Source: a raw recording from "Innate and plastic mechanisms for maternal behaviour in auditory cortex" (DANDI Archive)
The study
The authors imaged calcium in excitatory or inhibitory neurons of the auditory cortex of female mice while playing pure tones, recorded pup distress calls, and calls morphed to be faster or slower. Virgin females can learn to retrieve pups while co-housed with a mother and litter; the study asks how much of the cortex's sensitivity to calls is innate and how experience and oxytocin shape it.

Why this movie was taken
It is one of many recordings made at baseline and after co-housing. This C57BL/6 virgin female is pup-naive, before co-housing. Calls morphed in tempo (changed interval between syllables) were played; sound times are not stored, and the session name's numbers are not explained. In vivo two-photon imaging of a calcium indicator (type not recorded) in inhibitory neurons; brighter means more calcium, which rises with firing. One grey panel, about 0.26 s per frame, 58.62 s, an excerpt (raw frames 289-522 of 820). A 5-frame running mean (1.3 s) and smoothing blur fast events; motion and bleaching are uncorrected; fine flicker is photon noise. Fixed contrast; scale not recorded; view may be rotated or mirrored. It was not chosen for content and may be uneventful.

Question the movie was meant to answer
Does calcium in inhibitory neurons of a naive female change while tempo-morphed calls are played, and if so in which cells and when?

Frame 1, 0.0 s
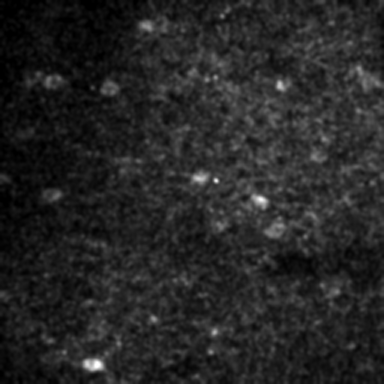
Inhibitory neurons make up a minority of cortical cells, so the indicator marks only about a dozen or so scattered somata here, set in a faint mesh that is probably their dendrites and axons, with unlabelled excitatory cells unseen between them. In auditory cortex generally, sound arriving through the thalamus and local excitatory cells drives these interneurons, and their GABA release limits the size and timing of excitatory responses. Firing opens voltage-gated calcium channels, so a burst should brighten the soma within a fraction of a second and then fade over a second or more. Tempo-morphed pup calls test whether this inhibition already follows syllable rate in a female with no pup experience.

At this moment several somata are dim rings with dark centres, as expected when the indicator stays in the cytoplasm and out of the nucleus, which suggests healthy cells at low calcium. A few compact cells are much brighter, but one frame cannot separate recent firing from strong expression, cell type or focal depth. The tiny intense spots are too small for somata and could be processes or autofluorescent granules. The dark gap among the neuropil is probably a blood vessel's shadow. This frame is the reference against which rises can be judged.

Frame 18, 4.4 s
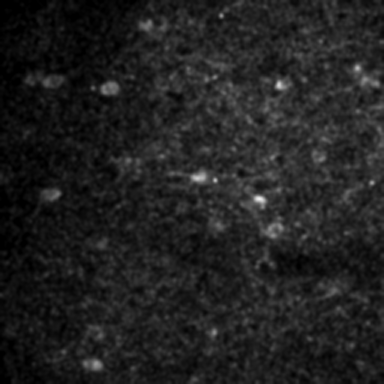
The brightest interneuron at the start, the isolated soma near the lower edge, is probably clearing calcium after a burst that began before this excerpt. Its signal falls mostly within the first 1.5 s and then stays low, as expected when pumps and exchangers remove calcium after firing slows. At least part of its initial brightness was therefore transient rather than strong expression.

Other cells do not follow it. A process below the vessel shadow brightens around 1.5-2.0 s and is faint again by 2.8 s, possibly a brief dendritic calcium rise. One formerly ring-like soma on the darker side brightens modestly from about 2.8 s, while the compact cell beside the intense spot shows a clearer process by 3.6-4.4 s.

A slight focal shift could explain some of this, because other rings sharpen and calcium-independent-looking specks fade or appear. The surrounding neuropil also dims gradually. This scattered timing gives no sign of a shared, call-driven response, and without sound times none can be assigned.

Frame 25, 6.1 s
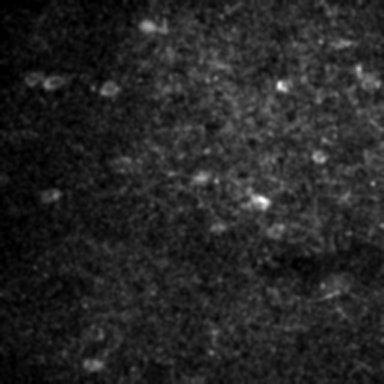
The tissue probably moved slightly in depth here, so most changes reflect a different slice through the interneurons rather than firing. Between about 5.1 and 5.6 s, the central compact cell loses its process and dims, the fine branches at the end of the vessel shadow vanish, and another process below it sharpens. Several somata on the darker side become clearer rings as the plane cuts through their nuclei. A small movement by the mouse could do this. This makes the compact cell's "clearer process" in the last note more likely a focal effect.

A few rises could still be calcium. The brightest soma, just above a ringed neighbour, brightens but also broadens, which fits a new plane. The small compact soma farther up dips near 5.6 s and recovers by 6.1 s, while a ringed soma to its lower right and the nearby neuropil gain signal over the same half second. In other work, movement itself can drive cortical interneurons, so even a real shared rise would not establish a call response.

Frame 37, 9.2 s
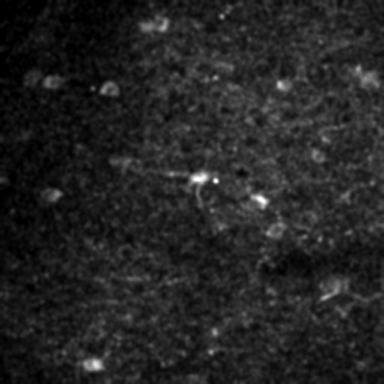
Several interneurons probably fire together briefly, with the small ringed cell on the brighter side the clearest case. Its cytoplasm brightens about threefold to a peak around 6.7-7.2 s while its ring outline holds, then fades to a faint ring by 8.7-9.2 s, a plausible course for a short burst followed by calcium clearance. The compact soma farther up climbs well above its earlier level over the same second, and one soma of the pair near the upper edge and the soma just below the central cell also nearly double before fading. The nearby neuropil rises with them. Local inputs and interneurons may therefore have been active together, perhaps after the suspected movement, though a spindle-like process that appears at the same time shows that depth may have changed too.

The decline is less certain, because the tissue is probably moving back toward its earlier depth. From about 7.7 s the central compact cell brightens, its processes reappear and the adjacent spot, unlikely to be calcium-dependent, returns with them. The lower-edge soma starts brightening at the same time and doubles by 9.2 s with its outline unchanged, so a new calcium rise is at least as likely there as a depth effect. No call response can be assigned.

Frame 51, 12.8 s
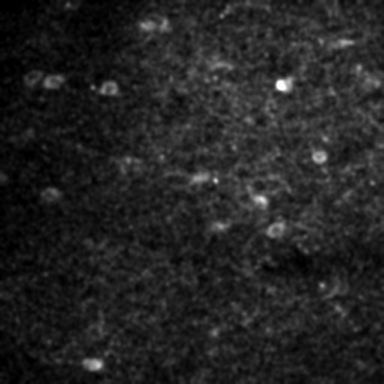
The lower-edge interneuron probably carries a slow calcium rise of its own. It peaks near 10.8 s at about twice its level at 7 s, then declines steadily through 12.8 s with its outline unchanged, a course of several seconds that suggests sustained firing followed by clearance. The central cell and its neighbouring spot also dim after about 10 s, so some change of depth accompanies the decline.

Two interneurons on the brighter side probably fire together at the end of this interval. The small compact soma stays nearly steady until about 12 s and more than doubles by 12.8 s. The small ringed interneuron below it, faint at 11-12 s, rises nearly threefold over the same second and keeps a clear dark nucleus. These cells also rose together around 6-7 s, so they may share an input.

The tissue shifts just beforehand: the central cell loses its lower process and the soma beside the vessel shadow fades. Neither follows the pair's jump, which favours calcium over depth, although a process appearing near the upper edge at 12.8 s shows that the plane may still be moving. In other work, movement reaches auditory cortical inhibition partly through motor cortex inputs to PV cells (PMC8058405), and VIP cells are reported to be activated too (PMC6751373). Movement could therefore explain both episodes as well as sound could; these cells' subtype is unknown.

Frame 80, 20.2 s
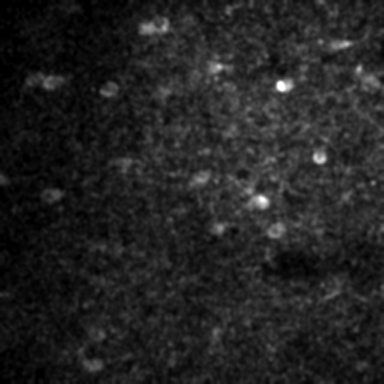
The pair of interneurons on the brighter side probably completes one calcium transient and begins another. Both somata peak near 13.6 s, about three times their level just before, then fade, the ringed cell reaching a faint outline by about 17 s as expected when calcium is cleared after firing. At the peak its nucleus stays dark and the surrounding somata do not brighten with it, so a return of the same plane does not easily explain the rise.

Both cells brighten again from about 19 s to 20.2 s, but this rise is less secure: the central compact cell dims and loses its neighbouring spot, the lower-edge soma fades and the spindle reappears, so depth has changed again.

The pair's rises near 6.9, 13.6 and 20.2 s are spaced by roughly 6.6 s, each close to a suspected tissue shift. Repeated sounds, movements, or sounds that make the mouse move could produce this; three episodes cannot separate them. The central cell, one soma near the upper edge and the process below the vessel shadow instead brighten around 15.4-16.4 s, so the population is not rising together.

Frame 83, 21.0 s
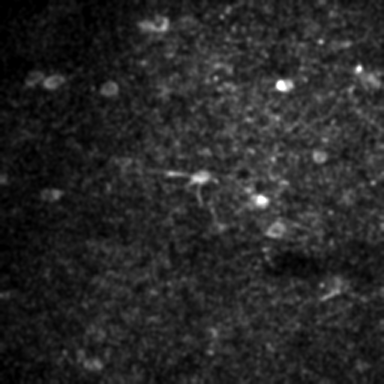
A broader rise in activity probably begins here, at the moment the tissue returns toward its earlier depth. The central interneuron roughly doubles in brightness by 21.0 s, the soma beside the vessel shadow gains nearly as much, and the edge interneuron, the brightest soma above its ringed neighbour and the neuropil start to climb. Common input could do this. Depth contributes, however: a thick process to the central cell's side appears by 20.5 s and a thinner one below it becomes distinct, while the spindle near the upper edge fades as the process below the vessel shadow sharpens, so some structures exchange places as in a new optical slice. The interval alone cannot divide the central cell's gain between the two.

The earlier pair separates. The small ringed interneuron dims by more than a third within 0.8 s and its dark nucleus becomes less distinct, while the compact soma stays bright. That fall is faster than its decline after 13.6 s and coincides with the shift, so the shared rise suggested at 20.2 s remains uncertain. Nothing here ties either cell to a call.

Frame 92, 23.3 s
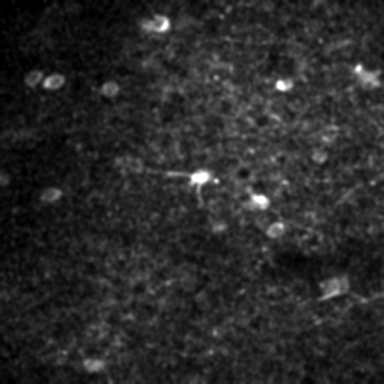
Many interneurons now probably raise their calcium together, the clearest sign of shared activity so far. Between 21.0 and 23.3 s the central soma climbs steadily to more than three times its level at 20.2 s, rather than jumping with a tissue shift. The brightest soma above its ringed neighbour peaks near 22.3 s, the edge interneuron rises to about twice its earlier level, and the curved soma near the upper edge, the soma beside the vessel shadow and one darker-side soma brighten with them, as does the neuropil. The central cell's long process and lower dendrites shine along their length, as they would if calcium rose throughout the cell.

Depth alone explains this poorly. The soma adjoining the curved cell and another darker-side ring change little, although a shift of plane should affect neighbours alike. The tissue still moves somewhat: the central cell's neighbouring spot returns only around 22.5-23.3 s and round dark gaps in the neuropil become clearer.

The response is not uniform. The small ringed interneuron stays low, the compact soma dips near 22.3 s and then recovers, and the lower-edge soma is dim until it partly recovers by 23.3 s. Sound, arousal or movement could provide the common drive; without sound times none can be chosen.

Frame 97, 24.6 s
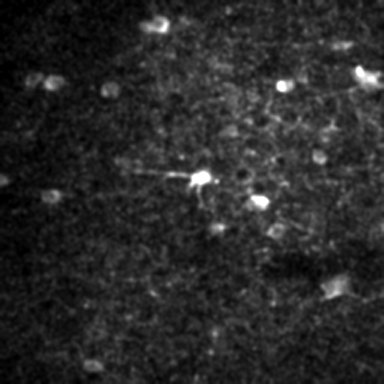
The shared rise probably reaches its widest extent, with most labelled interneurons holding raised calcium. The edge interneuron's soma brightens by more than half between 23.3 and 24.6 s, the intense spot merges with it and a thin dendrite becomes visible running from it, so that spot is more likely part of this cell than a separate granule. The soma just below the central cell nearly doubles. The central, curved upper-edge and brightest somata stay two or more times their usual level, and fine processes throughout the upper neuropil brighten and outline unlabelled cell bodies. Fuller calcium in dendrites could reveal these processes without a new plane.

The image texture between the cells holds steady, and the central cell keeps its long process, dendrite and neighbouring spot, which favours activity over a large shift. The spindle near the upper edge sharpens, so a small change of depth remains likely.

The small ringed interneuron joins late, rising about 1.7-fold by 24.6 s, and the compact soma rises modestly with it. The lower-edge soma stays low and one darker-side ring is unchanged. So many interneurons active together would release GABA broadly onto local excitatory cells, but their activity is not visible here.

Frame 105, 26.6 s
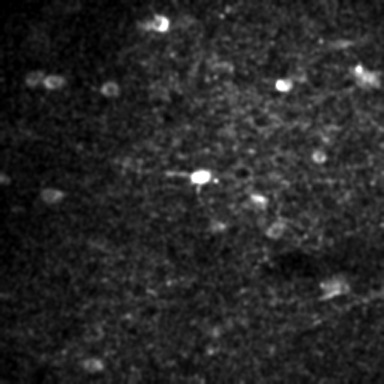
The interneurons probably hold their shared calcium rise while some cells begin to clear it. The central interneuron reaches its greatest brightness near 26.4 s, about twice its usual level or more because the soma meets the top of the display range; that clipping also helps make it look smooth. The curved soma near the upper edge peaks at the same time, the compact soma stays more than twice its usual level, and the small ringed interneuron rises a little further with its dark nucleus clear.

Other cells are already falling. The brightest soma above its ringed neighbour loses almost half its signal and shrinks to a narrow cap, the edge interneuron dims from its peak, and the soma below the central cell fades by about a third. Different firing durations or calcium buffering could separate these cells.

A slight drift in depth also contributes, since the central cell's thin lower dendrite and the far part of its long process fade as its soma brightens, and the cap-like outline suggests a different cut through the brightest soma. The central cell keeps its neighbouring spot, and its overall form still resembles that in dimmer periods, so the plane has not moved far.

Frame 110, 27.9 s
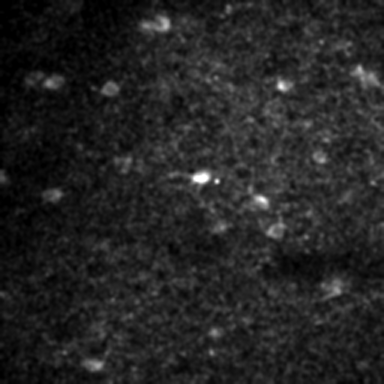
Most interneurons probably clear calcium together as the shared rise ends. Between 26.6 and 27.9 s the compact soma and the curved soma near the upper edge lose nearly half their signal, the edge interneuron falls by about 40%, and the central interneuron, the soma beside the vessel shadow and the small ringed interneuron fall by roughly a quarter to a third. Cells that began rising at different times decline within about the same second, as expected if a common input is withdrawn and pumps and exchangers then remove calcium.

A small drift in depth may add to this: the central cell's lower dendrite fades, the spindle disappears, and the lower-edge soma sharpens and brightens slightly. The spot beside the central cell does not dim as the soma does, so loss of focus there is an unlikely cause. The edge cell's intense spot fades with its soma, consistent with both belonging to one neuron.

The full episode, from about 21 to 28 s, lasted longer than either rise of the compact and ringed pair near 7 and 13.6 s. That could reflect continued input or a change of state; no sound time allows it to be matched to a call.

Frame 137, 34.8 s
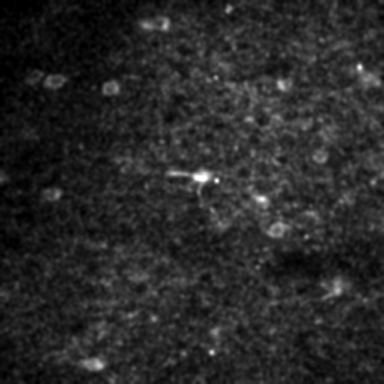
A smaller group of interneurons probably fires together near 30-31 s. The compact soma on the brighter side brightens by about 40% from 29.2 to 30.7 s, while the central soma gains nearly half again and one darker-side soma almost doubles; the bright part of the edge cell rises too. All fall by about 32.3 s, as expected when firing slows and calcium is cleared. The spot beside the central cell does not brighten with its soma, which favours calcium over depth. The small ringed interneuron does not join, so it and the compact soma do not always share an input.

The lower-edge interneuron follows later, brightening to a peak near 31.7 s and returning by 33.3 s with its outline unchanged. Its different timing again suggests a separate drive.

The central interneuron's later swings look more like tissue movement. Its soma blurs and loses its process around 32.5-33 s, and its neighbouring spot weakens with it. By 34.8 s its soma, long process and lower dendrite are bright and sharp, the spot has returned, and nuclei are clear in the darker-side cells, indicating a nearby but different slice. Without sound times the brief shared rise cannot be assigned to a call.

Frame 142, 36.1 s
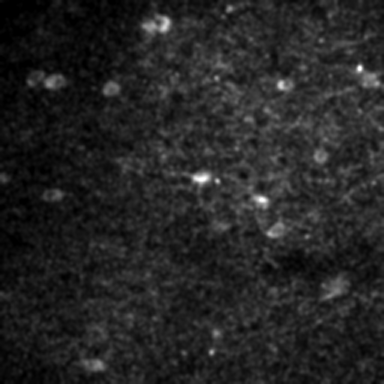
The curved interneuron near the upper edge probably begins a calcium rise of its own. Its soma more than doubles between about 34.6 and 36.1 s while its ring-like outline is kept, and the soma touching it changes far less. Firing in this one cell explains that contrast better than a movement of the plane, which should affect both.

The tissue also shifts in depth, swapping some interneuron processes for others. The central interneuron gradually loses its long process and lower dendrite, and its neighbouring spot weakens, while long, thin fibres, probably dendrites or axons, come into view around the edge interneuron from about 35.6 s. On the darker side, two somata lose their clear nuclei and a faint neighbour becomes more distinct. The 1.3 s averaging could stretch a quick jump into this smooth change.

The compact soma brightens only slightly and shows a dark nucleus beside a bright cap, so the plane is cutting it differently. The lower-edge soma and nearby neuropil dim, so there is no population-wide rise that could mark a call response.

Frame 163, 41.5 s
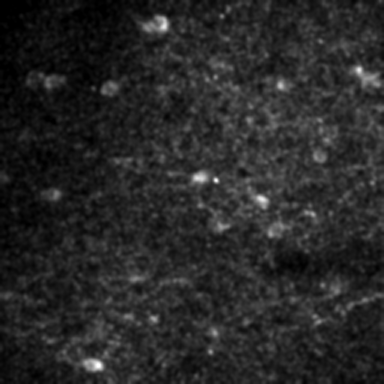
The curved interneuron near the upper edge probably keeps firing, holding high calcium through most of this interval. It climbs to a peak near 40 s, about three times its level at 34 s, and only partly fades by 41.5 s. At the peak its ring outline matches the one it had near 26 s, at similar brightness, while the soma touching it stays level, so a change of depth is an unlikely cause.

The lower-edge interneuron is a second candidate: it brightens modestly from about 40.2 s and clearly by 41.5 s. Firing could contribute, but fine processes appearing around it may indicate a more central cut. The plane probably drifts, because a long, beaded fibre, probably a dendrite or axon, emerges below the vessel shadow by 40.4 s and is sharp at 41.5 s, while the soma next to it has been fading since about 38.9 s.

The central interneuron dims between 40.4 and 41.5 s and loses its lower dendrite, yet its neighbouring spot stays bright. The two usually faded together before, so some calcium clearance is possible. The compact soma on the brighter side dims slowly, while the small ringed cell below it ends little changed. The cells diverge, giving no population-wide, call-like rise.

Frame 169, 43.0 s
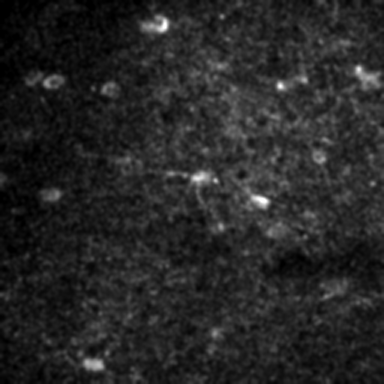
The tissue probably moves back toward a depth where the central interneuron's dendrites lie in the imaging plane. From about 42.2 s its lower dendrite emerges and its long process sharpens; both are clear by 43.0 s. Meanwhile, the beaded fibre below the vessel shadow fades and nuclei become distinct in several darker-side somata and the small ringed interneuron, a mixture that calcium alone would not produce.

The central cell's neighbouring spot fades by 43.0 s while the soma brightens, so the two need not share a depth. Their mismatch at 41.5 s was therefore weak evidence for calcium clearance. The lower-edge soma dims as nearby processes fade, which also weakens its calcium candidacy.

The brightest soma above its ringed neighbour brightens from 42.2 s, as does the compact soma farther up. Firing could contribute, but a process extends from the first and a fragment appears beside the second, so a new slice is likelier. No call response can be assigned.

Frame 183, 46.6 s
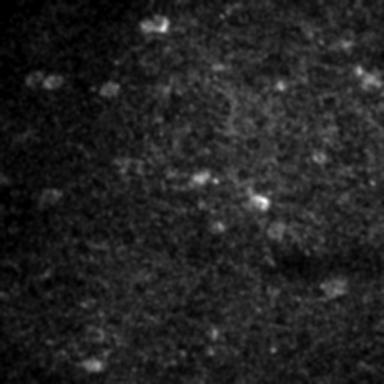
The tissue probably drifts in depth until about 45.3 s and then moves faster, carrying the central interneuron partly out of the imaging plane. Its lower dendrite is nearly lost by 44.8 s and its long process shortens, yet the soma stays bright to 45.3 s before dimming sharply by 46.6 s. A calcium rise and clearance could add to this, but the neighbouring spot also brightens and then fades with the soma, as a passing slice would predict. That spot tracks the soma more closely here than my last note suggested.

Other cells support a new cut. The brightest soma narrows by 45.3 s, then broadens and regains a process, while the soma beside the vessel shadow fills out. The fragment beside the compact soma disappears well before that soma fades at 46.1-46.6 s, so calcium clearance there remains possible. The small ringed cell keeps its nucleus and dims only slightly. No interneuron shows a secure rise that could be a call response.

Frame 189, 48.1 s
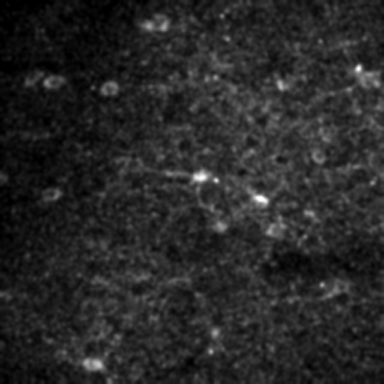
The curved interneuron near the upper edge probably clears calcium here, ending the long rise that began near 35 s. Its signal falls by about half between 46.1 and 48.1 s while the soma touching it changes little. Its ring also becomes less distinct, so depth may contribute.

The tissue probably returns quickly to the depth holding the central interneuron's dendrites, then stays there briefly. Its soma brightens from 47.1 s, the long process and curved lower dendrite emerge by 47.6 s, and all three hold to 48.1 s. That plateau, with nuclei sharpening in the darker-side cells and round unlabelled gaps opening in the neuropil, fits a stable new slice better than a decaying burst, and makes the dimming by 46.6 s more likely a depth effect too.

A long thin dendrite now runs from near the edge interneuron into the neuropil, probably belonging to that cell, while its soma becomes patchier and its intense spot stays bright. The small ringed interneuron dims by about 47.4 s and partly recovers, so its change is probably optical. The lower-edge soma and the surrounding neuropil start to brighten at 48.1 s, too late in this interval to judge.

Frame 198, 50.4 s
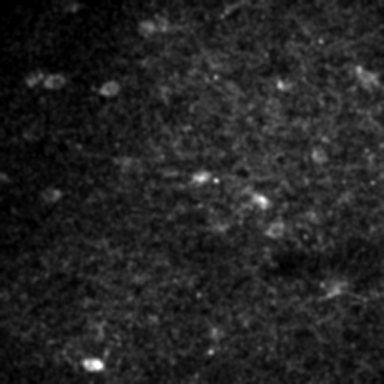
The lower-edge interneuron and the surrounding neuropil probably show a real calcium rise together, in a cell that took little part in the broad rise at 21-28 s. By 48.6 s the soma brightens sharply, reaching almost three times its level at 47 s near 49.7 s with its outline unchanged. The neuropil around it gains nearly 40% and the upper neuropil about 13%, and the compact soma on the brighter side gains modestly, while the central cell keeps its long process and lower dendrite and the darker-side cells keep their nuclei. The plane is therefore roughly stable, although fine branches appearing near the edge interneuron show some movement. A shared input, from sound, arousal or movement, could produce this; without sound times it cannot be called a call response.

From about 49.7 s depth changes again. The central cell loses its dendrites and dims, the soma below the vessel shadow fills out, and nuclei blur in the darker-side cells and the small ringed interneuron. The neuropil's fall may thus be partly optical. The lower-edge soma stays bright through this shift, which fits continued firing or slow clearance, though a favourable cut could also keep it bright.

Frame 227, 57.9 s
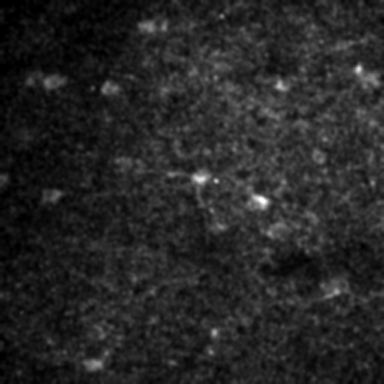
The lower-edge interneuron probably clears calcium in two steps after the rise seen at 48.6 s. Its soma falls by about a third from its peak to 51.7 s, holds near that level until about 53.8 s, then drops to its resting level by 54.8 s and stays low. Firing may have continued at a lower rate before stopping. The second drop coincides with a tissue shift, but the signal does not return when the plane recovers. By 57.9 s the central interneuron's long process and lower dendrite are back, as they were at 48.6 s, yet the lower-edge soma is now much dimmer. That favours calcium over depth, though nuclei on the darker side are now blurred, so the slice is not identical.

The tissue still moves: the beaded fibre below the vessel shadow reappears around 51.7 s and fades, and the central cell and its spot are weakest at 54.3-54.8 s before recovering together. The small ringed interneuron fades and then regains its outline similarly, so its recovery is probably optical.

The compact soma does not share the long plateau, so any shared input around 48.6 s probably had cell-specific effects. Without sound times, this rise cannot be called a call response.

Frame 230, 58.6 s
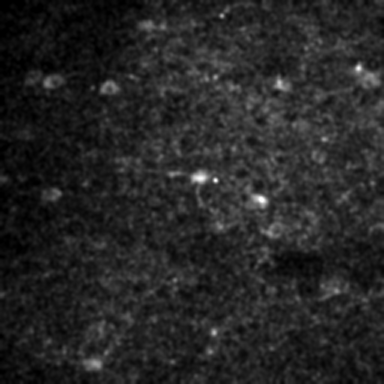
The tissue probably moves slightly in depth again, with no clear new firing. The darker-side somata regain dark nuclei, most clearly by 58.6 s, as does the cell below the brightest soma. A thin fibre joins the speck near the upper edge, and another extends from near the edge interneuron. The small ringed interneuron dims from 58.1 to 58.4 s, which could be either calcium clearance or the new cut.

The central cell brightens and keeps its long process and the upper part of its lower dendrite, its neighbouring spot returning with it, so this is probably optical. With nuclei clear again the slice resembles the one at 48.6 s more closely than it did at 57.9 s. The lower-edge soma nevertheless stays much dimmer than it was then, which strengthens the case that its earlier plateau was a real calcium rise.

The broad rise at 21-28 s, shared by most labelled somata, remains this excerpt's strongest candidate for population activity, with the lower-edge cell's rise at 48.6 s a separate, more local one. Without sound times the naive female's response to call tempo stays unresolved.

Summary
Auditory cortical interneurons receive thalamic and local excitatory input, and in other work their GABA release shapes the size and timing of excitatory responses. Here, about fifteen labelled somata and their processes showed both single-cell and shared calcium changes amid modest, repeated shifts in tissue depth. The main event ran from about 21 to 28 s: the central, edge, compact, curved upper-edge and brightest somata, the soma beside the vessel shadow and some darker-side cells rose together, most of them to about twice their usual level, with the neuropil. At its widest, near 24.6 s, about 11 of 15 somata were raised, against at most about four at other times. Most cells then dimmed together by about 28 s. A few cells did not join, including the lower-edge soma. The small ringed and compact somata rose near 7 s and again to a peak at 13.6 s; their 20.2 s rise is less secure. The curved upper-edge soma had a second, separate rise from about 35 to 47 s. The lower-edge soma started bright and dimmed within 1.5 s, then rose again near 10.8, 31.7 and 41.7 s and most strongly at 49.7 s, before fading in two steps by 54.8 s. Its 41.7 s rise is the least certain, because depth was changing.

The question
The movie answers this partly. Calcium probably does change in many of these interneurons while tempo-morphed calls are played: in most of them together at 21–28 s, in the ringed and compact pair near 7 and 13.6 s, and in the curved and lower-edge somata at their own times. The frames at 20.2, 24.6 and 27.9 s show the shared rise and fall, and neighbouring cells that stay level make depth alone an unlikely cause. The frames at 20.2, 46.6 and 54.3 s show how strongly depth can still alter the view. Whether calls or their tempo caused any rise is not answered, because sound times are missing and averaging blurs fast responses.

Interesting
1. Most somata rise and fall together at 21–28 s, yet the lower-edge cell stays low. A change of arousal or movement could do this: in other work, auditory cortical SOM and other neurons can be either raised or lowered when arousal increases (PMC10216262). Sound or a residual change of depth could contribute. I am fairly confident of a shared calcium rise, not of its cause. Pupil and running records, sound times and a calcium-independent reference fluorophore would separate these.

2. The small ringed cell peaks near 6.9, 13.6, 20.2 and about 25.5 s, intervals of roughly 5–7 s, with only weak, less regular rises later. Repeated sounds could set this spacing, or movements could. My confidence is low. Aligning the whole recording to the sound times would test it.

3. The lower-edge and curved upper-edge interneurons hold high calcium for several seconds at times of their own. Sustained firing, slow calcium buffering or favourable cuts could explain it, and subtypes may differ. My confidence is moderate that calcium rose, lower that firing was sustained. Volumetric imaging with targeted electrical recording, then subtype staining, could test this.

